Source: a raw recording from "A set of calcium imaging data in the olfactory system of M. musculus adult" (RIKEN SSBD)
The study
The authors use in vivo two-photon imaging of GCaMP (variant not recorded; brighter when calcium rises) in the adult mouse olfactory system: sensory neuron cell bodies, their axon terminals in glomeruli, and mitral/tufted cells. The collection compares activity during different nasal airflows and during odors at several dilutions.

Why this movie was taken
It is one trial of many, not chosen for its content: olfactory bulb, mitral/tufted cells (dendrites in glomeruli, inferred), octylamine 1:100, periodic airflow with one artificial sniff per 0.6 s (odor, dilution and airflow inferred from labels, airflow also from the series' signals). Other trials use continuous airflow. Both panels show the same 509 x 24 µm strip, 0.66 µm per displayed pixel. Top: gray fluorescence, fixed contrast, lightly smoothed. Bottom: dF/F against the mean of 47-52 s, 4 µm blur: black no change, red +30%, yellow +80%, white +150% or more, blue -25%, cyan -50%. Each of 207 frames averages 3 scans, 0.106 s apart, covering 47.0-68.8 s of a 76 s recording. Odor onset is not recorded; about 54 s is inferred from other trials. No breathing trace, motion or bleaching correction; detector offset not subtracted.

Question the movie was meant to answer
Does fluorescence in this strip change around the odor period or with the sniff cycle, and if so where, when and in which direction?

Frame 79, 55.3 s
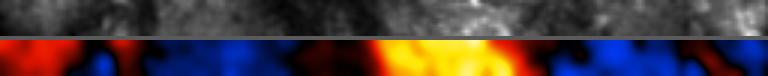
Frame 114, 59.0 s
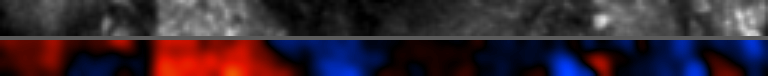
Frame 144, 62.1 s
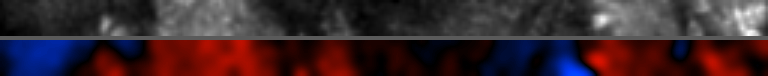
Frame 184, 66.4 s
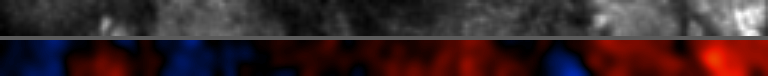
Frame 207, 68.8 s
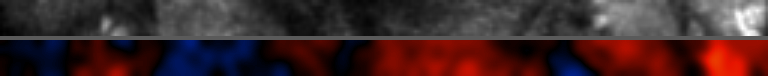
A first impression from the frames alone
A local sniff rhythm appears only after the odor and opposes the bright territories. Seen: the structure is stable before odor, dimmed at 55.0-58.1 s, then raised from about 61.3 s, reaching its brightest sampled levels near 64.4-65.0 s and pulsing to the end. The notes measured growth to 65-70% in near-opposition to the bright territories. Inference: an inhibited dendrite or interneuron may have been released, or odor may have shifted the sniff phase of its input. Because it dimmed before it activated, post-inhibitory rebound is one candidate, but growth over many sniffs is slow for simple rebound.

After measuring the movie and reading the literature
Odor-dimmed bulb patch later pulses with each sniff
In both of two trials with sniff-like airflow, a small patch of the mouse olfactory bulb that an odor had dimmed began to pulse with each sniff late in the odor, and then did so strongly and out of step with a nearby sniff-driven area for at least 8 seconds after the odor.

No test here can establish mechanism: there is no receptor block, cell identity, odor sensor, lower dose or reference channel. What is seen is nevertheless repeatable.

A small patch near the dim left end, about 45 um wide and cut by the strip edge, barely follows clean artificial sniffs before odor. During octylamine its bright body dims by nearly half, recovers slowly, overshoots and then pulses strongly with each sniff to the end of the excerpt. Dimming followed by elevation occurs in 4/4 trials. The strong post-odor rhythm occurs in 2/2 periodic-airflow trials, at almost the same lag behind the right bright territory (217 and 221 deg), and in 0/2 continuous-airflow trials, where the patch is raised but steady. A scan of the whole strip found the same patch: five of the nine tiles, out of 96, that gained rhythm in both periodic trials belong to it, and the other four are weak.

Several measurements go against the first reader. The rhythm does not wait for the odor to end: it is already present, near its later phase, at 57.4-60.3 s in both periodic trials. Growth across sniffs is significant in one trial only (p=0.0045; the other p=0.09). It opposes only the right territory, 35-40 deg off antiphase; the left one largely loses its rhythm after odor. A shift of an existing rhythm is not supported, because the earlier lag was inconsistent.

In-plane motion does not explain it: the spot keeps its profile between peak and trough (correlation 0.993 and 0.995), and a one-pixel shift would matter by 3.5% at most. Axial motion remains possible. Averaging three scans leaves about 5.6 frames per sniff, so the rhythm is not aliased. Because the excerpt stops at 68.8 s, its true duration is unknown.

Two explanations are nearly tied. At about 40%, suppression fades and leaves a more excitable state that reveals a late sniff-timed drive. At about 38%, the patch is suppressed by high dose and excited by low or adapted drive, so residual octylamine would do the same; the early start favors this, while the lack of decay and the prompt fall of the odor-driven left end in 4/4 trials count against it.

The nearest paper I opened, PMC3578271, already reports odor-inhibited juxtaglomerular neurons, rebound in 4 of 7, and respiration-locked firing. What remains is the sustained late-phase rhythm and its dependence on periodic airflow, in one patch, probably one animal. The likely source paper could not be opened.

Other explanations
1. Dose or residual odor (about 38%). A territory inhibited by high dose and excited by low or adapted drive would turn on as adaptation and washout proceed: sniff-locked in periodic flow, tonic in continuous flow, late in phase. For: all match, and the rhythm's start during the late odor at the same phase in 2/2 periodic trials favors it. Non-monotonic mitral/tufted glomeruli are common; some cells switch to INHIBITED at higher dose. Against: no decay by 68.8 s, and the odor-driven left end falls below baseline at once in 4/4 trials. Not testable: no other dose, no odor sensor.

2. Release from the left bright territory (about 10%). It loses its rhythm as the patch gains one in 2/2 periodic trials. Against: in 2/2 continuous trials that territory stays raised (+0.19, +0.24) while the patch is also raised.

3. Depth motion or blood-flow artefact (about 8%). Against: stable profile shape, same sniffing without rhythm before odor, other bright structures keep amplitude and phase. Not excluded: axial motion, no reference channel.

4. Scattered neighboring light (about 4%). Against: the left neighbor barely pulses after odor, and the dim end pulses less (0.06-0.10) at a different lag, 184 deg.

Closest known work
Nearest: PMC3578271 (opened). Mouse juxtaglomerular neurons and glomeruli with INHIBITED and OFF responses; 4 of 7 inhibited neurons rebounded above prestimulus spiking after odor; background spiking is respiration-locked; inhibited cells cluster around inhibited glomeruli. Same: suppression, overshoot, clustering. Left as new: a patch with almost no rhythm to clean sniffs that gains a consistent late-phase one for at least 8 s (2/2 trials), dependent on periodic airflow (0/2 continuous). Not found in the passages read.

PMC11908152 (opened): suppressed and non-monotonic mitral/tufted glomeruli; supports the dose rival; post-odor rhythm not in passages read.
PMC13116878 (opened): basal glomerular activity depends on airflow; no odor-history phase effect in passages read.
PMC6397952 (opened): mitral/tufted cells that respond to concentration decrements, on a single-sniff scale.
PMC7378796 (opened): sniff-locking of bulb neurons.
PMC3610170 (opened): warns that sniff bursts at odor offset can mimic responses; the unchanged post-odor rhythm of the right territory argues against that here.
PMC5719977 (opened), PMC3027679 (opened): background adaptation and flow effects; no match in passages read.

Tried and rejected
- Rhythm strictly after odor: rejected; it is already present in raw pixels at 57.4-60.3 s in 2/2 periodic trials.
- Existing rhythm changing phase: not supported; pre-odor lag inconsistent between trials.
- Growth as a general feature: narrowed to 1/2 trials.
- In-plane motion: rejected by shift size and stable profile; registration itself was a weak test.
- Apparent structural shift at odor onset in the color panel: averaged gray images keep the spot in place.
- Single-spot origin: rejected; five connected tiles pulse together in both trials.
- Clean absence of odor-period pulses in continuous flow: rejected. The spot has small pulses then (0.059-0.095) in 2/2 trials; phase against the post-odor rhythm is meaningless there because none exists.
- Data handling: 3-scan averaging gives 0.106 s frames, about 5.6 per sniff, so 1.67 Hz is not aliased, though waveform is blurred. A strip average or smoothing would not change amplitude selectively after odor. The excerpt ends at 68.8 of 76 s and starts at 47 s, so return to baseline and earlier similar episodes are untested. The 8-bit contrast limits clip the second trial slightly (max 1.0), which could understate its growth.

